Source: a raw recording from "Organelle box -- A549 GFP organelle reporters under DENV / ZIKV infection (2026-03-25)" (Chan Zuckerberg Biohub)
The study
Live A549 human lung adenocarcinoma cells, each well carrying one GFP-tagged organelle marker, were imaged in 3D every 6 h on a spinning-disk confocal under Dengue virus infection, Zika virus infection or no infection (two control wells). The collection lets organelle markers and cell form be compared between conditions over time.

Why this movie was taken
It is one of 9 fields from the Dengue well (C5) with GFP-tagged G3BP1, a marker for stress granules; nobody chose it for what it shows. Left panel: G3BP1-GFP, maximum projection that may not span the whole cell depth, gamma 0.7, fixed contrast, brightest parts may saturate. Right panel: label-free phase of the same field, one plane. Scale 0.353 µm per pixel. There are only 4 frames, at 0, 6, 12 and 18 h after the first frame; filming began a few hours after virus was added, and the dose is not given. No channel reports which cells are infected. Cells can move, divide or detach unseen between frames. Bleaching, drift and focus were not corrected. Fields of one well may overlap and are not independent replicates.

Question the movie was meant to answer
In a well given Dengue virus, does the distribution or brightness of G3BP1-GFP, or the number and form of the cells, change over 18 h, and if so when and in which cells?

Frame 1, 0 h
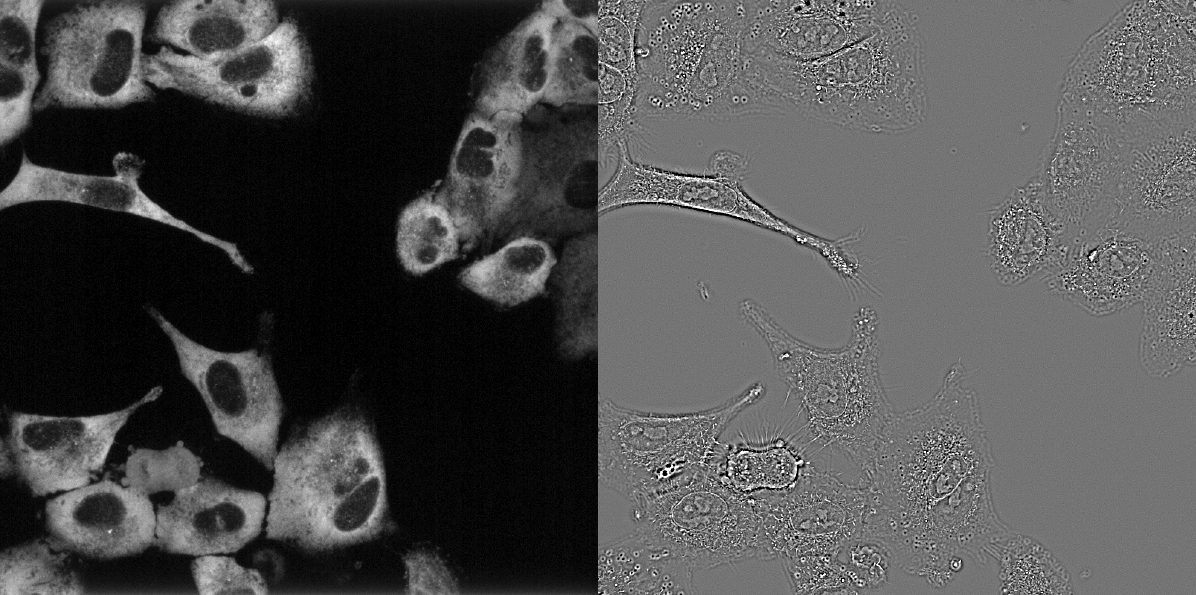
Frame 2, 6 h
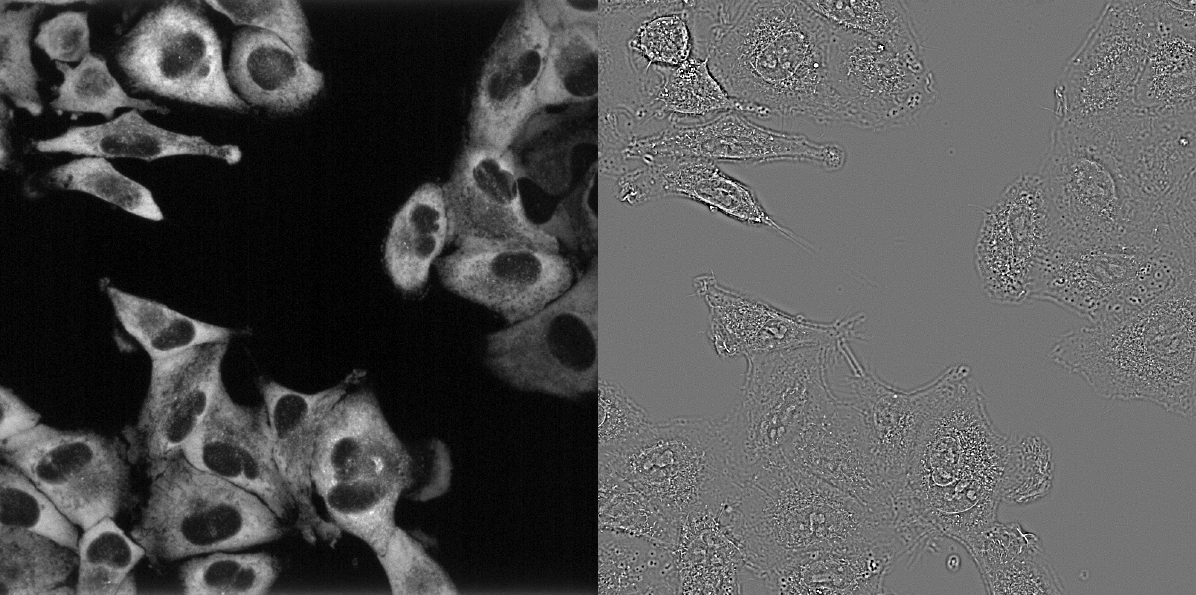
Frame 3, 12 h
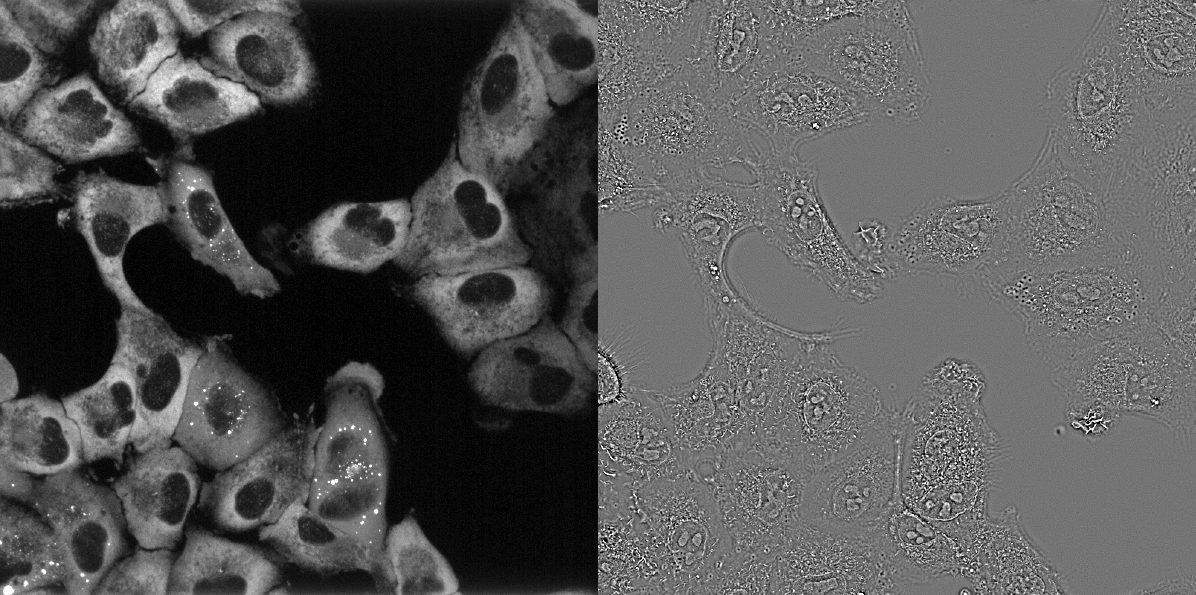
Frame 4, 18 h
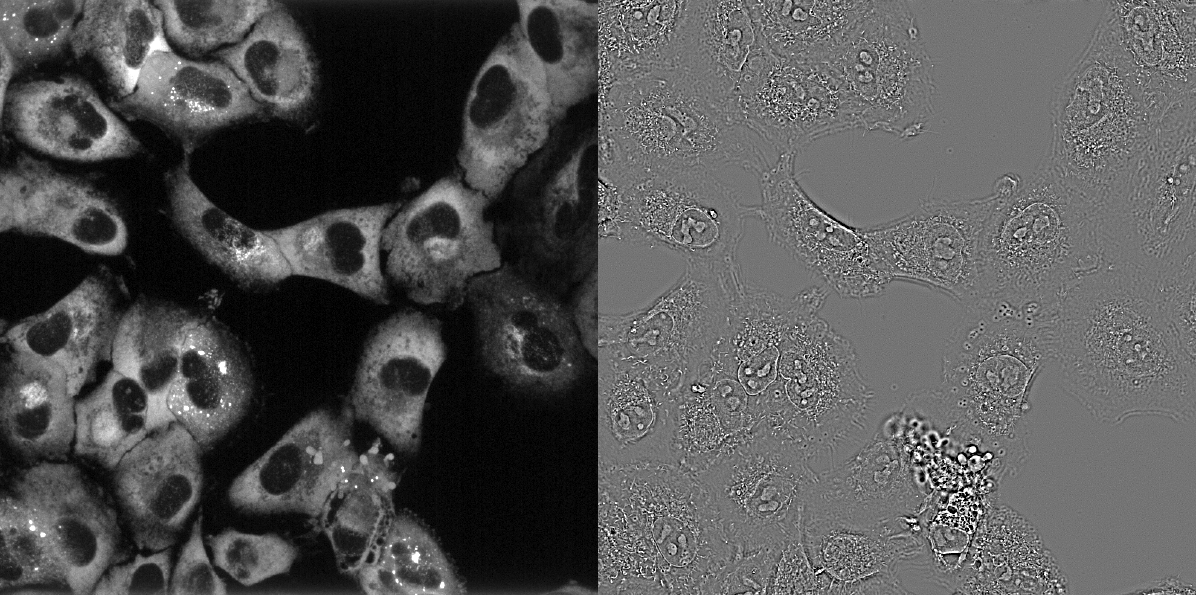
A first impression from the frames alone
A perinuclear zone that was dim or neutral for G3BP1 becomes the brightest part of the cell, without compact granules. At 12 h, cells in the lower group have a grainy zone beside the nucleus that is dimmer than, or equal to, the rest of the cytoplasm, as expected where crowded membranes leave less cytosol. At 18 h, what are probably some of the same cells carry a hazy patch in that position, roughly twice as bright as nearby cytoplasm in the two clearest cases. Added membrane alone should exclude a cytosolic protein, so a change from neutral or dim to bright suggests that G3BP1 is binding something there. Viral RNA on remodelled ER is a candidate, as are a microtubule-organising-centre deposit similar to an aggresome and locally thick cytoplasm. No comparable patch was noted in the control fields examined. The compartment's identity is a guess.

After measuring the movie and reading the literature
Stress-granule protein gathers beside nucleus after Dengue virus
In a well given Dengue virus, two of the three cells pointed out had gathered the stress-granule protein G3BP1 into a hazy bright patch beside the nucleus by 18 hours, where what are probably the same cells had little of it 6 hours earlier; similar patches appear in the three other infected fields opened and no clear one was seen in two uninfected fields.

The tests that would identify this structure (dsRNA, NS3, ER and centrosome stains, a volume marker, the z-stack) cannot be run on these movies, and three automatic detectors failed to separate infected from control fields: up to 14 of 24 control nuclei scored. What follows rests on hand-placed measurements and visual comparison.

G3BP1 normally fills the cytosol and is thinner where membranes crowd beside the nucleus. In 2 of the 3 cells named, that arrangement reverses. The lobed-nucleus cell and its left neighbour have a juxtanuclear zone at 0.52 and 0.74 of their cytoplasm at 12 h; what are probably the same cells carry a hazy patch at 2.57 and 2.36 at 18 h. Patches are unsaturated, 50-81 µm2, and survive removal of compact granules. The third cell reaches 1.42 and is not brightest there. With four DENV_8 cells and one more here, 7 of 8 hand-picked cells exceed 1.5 at 18 h; 5 were clearly dim and 3 neutral at 12 h. They were chosen for their patches, identity across frames is unproven, and in one (B) the ratio rose mainly because cytoplasm dimmed.

By eye, patches occur in 3 of 3 other infected movies and not clearly in 2 of 2 uninfected ones. Semi-blind tiles gave strong calls in 12 of 80 infected and 0 of 40 control tiles, weak calls in 5 and 1. That is one Dengue well, so well-to-well variation is untested. A bright juxtanuclear spot in one cell at 6 h cautions against exact timing.

A maximum projection that may not span the cell could turn a change of thickness or sampled depth into brightness. Flat cells in phase and the grainy texture argue against this for the strong patches; it is not excluded for the weakest.

The cause is inferred. The best candidate, about 0.5, is the perinuclear flavivirus replication compartment: such ER concentrations measure 50-300 µm2, rise from about 16 hours after Zika infection and are reported for Dengue, and G3BP1 associates with Zika replication complexes. The main rival is fine granule material near the nucleus: spots rise in 3 of 4 infected fields, though not in DENV_6. A centrosomal deposit is possible.

No paper accompanies the record. The nearest opened, PMC6613768, already reports G3BP1 at Zika replication sites in fixed cells. Left as new is a live Dengue-well example and a tentative order, poor then rich.

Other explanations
1. Fine stress-granule or RNase L-body material clustered near the nucleus, not on replication membranes: about 0.25. For: compact spots rise from 0 to 18 h in 3 of 4 infected fields (DENV5 77 to 213, DENV8 28 to 290, ZIKV1 90 to 907; controls 98 to 111 and 23 to 35); several cells have both; some patches look like fused grains. Against: DENV6 has patches but no spot rise (110 to 123); the clearest patches survive opening.
2. Aggresome-like or centrosomal deposit: about 0.13. For: position; small centrosome-like specks in controls. Against: those specks are a few pixels wide and present from the first frame.
3. Cell thickness, or change in which depth the projection covers: about 0.08. For: no volume marker; projection may not span the cell; the right-cluster cell's 1.42 is within reach of this. Against: phase shows flat cells with ordinary perinuclear texture; the zone was dim or neutral at 12 h; patches have a grainy texture. This is an argument, not a test.
4. Display or clipping: under 0.02; contrast is fixed and main patches are unsaturated.
5. Ageing or crowding of the culture: about 0.02; controls crowd by 18 h without clear patches.

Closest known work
Nearest, PMC6613768 (opened): Zika, fixed Huh7, 24 h; diffuse G3BP1 in mock cells becomes strongly colocalised with dsRNA (its Fig. 5A caption suggests it shows this) and co-fractionates with replication complexes. Left as new here: Dengue well, live A549, a juxtanuclear haze, and the order poor-then-rich.
PMC4081823 (opened): Dengue-2, fixed HuH-7, 24 h; G3BP1 colocalises with viral RNA in puncta (Fig. S6). Differs: punctate; no perinuclear patch in the passages read.
PMC10754076 (opened): live perinuclear main replication compartments, Zika, with Dengue in its supplement. Same place, size and approximate timing. Differs: ER marker; no G3BP1 in the passages returned.
PMC11578589 (opened): IGF2BP2 moves to the perinuclear Zika replication compartment. Differs: different protein.
PMC10830107 (opened): West Nile and Zika RNAs condense with G3BP1; A549 form RNase L bodies; G3BP1 excluded from the SARS-CoV-2 replication organelle.
PMC8177694 (opened): Dengue activates RNase L in many A549 cells; bears on granule-bearing cells.
PMC13336449 (opened): sfRNA condensates with G3BP1; juxtanuclear sfRNA signal treated as replication organelle and masked out.
PMC12282152 (not opened; abstract): an arterivirus recruits G3BP1 to replication sites without stress granules.
PMC9640912 (not opened; title and abstract): live ER reporter during Dengue infection, not G3BP1.

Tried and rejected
Measurements against the reading: three automatic patch detectors did not separate infected from control fields. At 18 h in a check: 8 of 15 nuclei in DENV5, 8 of 19 in DENV8, 16 of 31 in DENV6, 13 of 24 in ZIKV1, but also 7 of 25 in uninfected1_1 and 14 of 24 in uninfected2_8. One control position (uninfected1_1, x39 y60) scored as high as real patches and was not inspected individually. By design these detectors also score bright cytoplasm between nuclei and dim neighbours, so I treat them as uninformative, but no objective prevalence exists.
A bright juxtanuclear spot is already present in a cell with two nuclei in the main field at 6 h (x379 y464, 1.7), so the phenomenon may not be confined to 18 h.
Shuffled tiles at 18 h: strong calls in 12 of 80 infected tiles (DENV8 7, DENV6 2, DENV5 2, ZIKV1 1) and 0 of 40 control tiles; weak calls in 5 of 80 and 1 of 40. Limits: I had seen the fields; two DENV8 tiles are probably one cell with an arc and granules; the Zika tile is a compact deposit; at least one visible patch in the main field (right-cluster cell) was not among the strong or weak calls.
uninfected1_5 could not be opened. The idea that the dim zone is virus-specific was dropped. "Added membrane alone should exclude" was not tested.

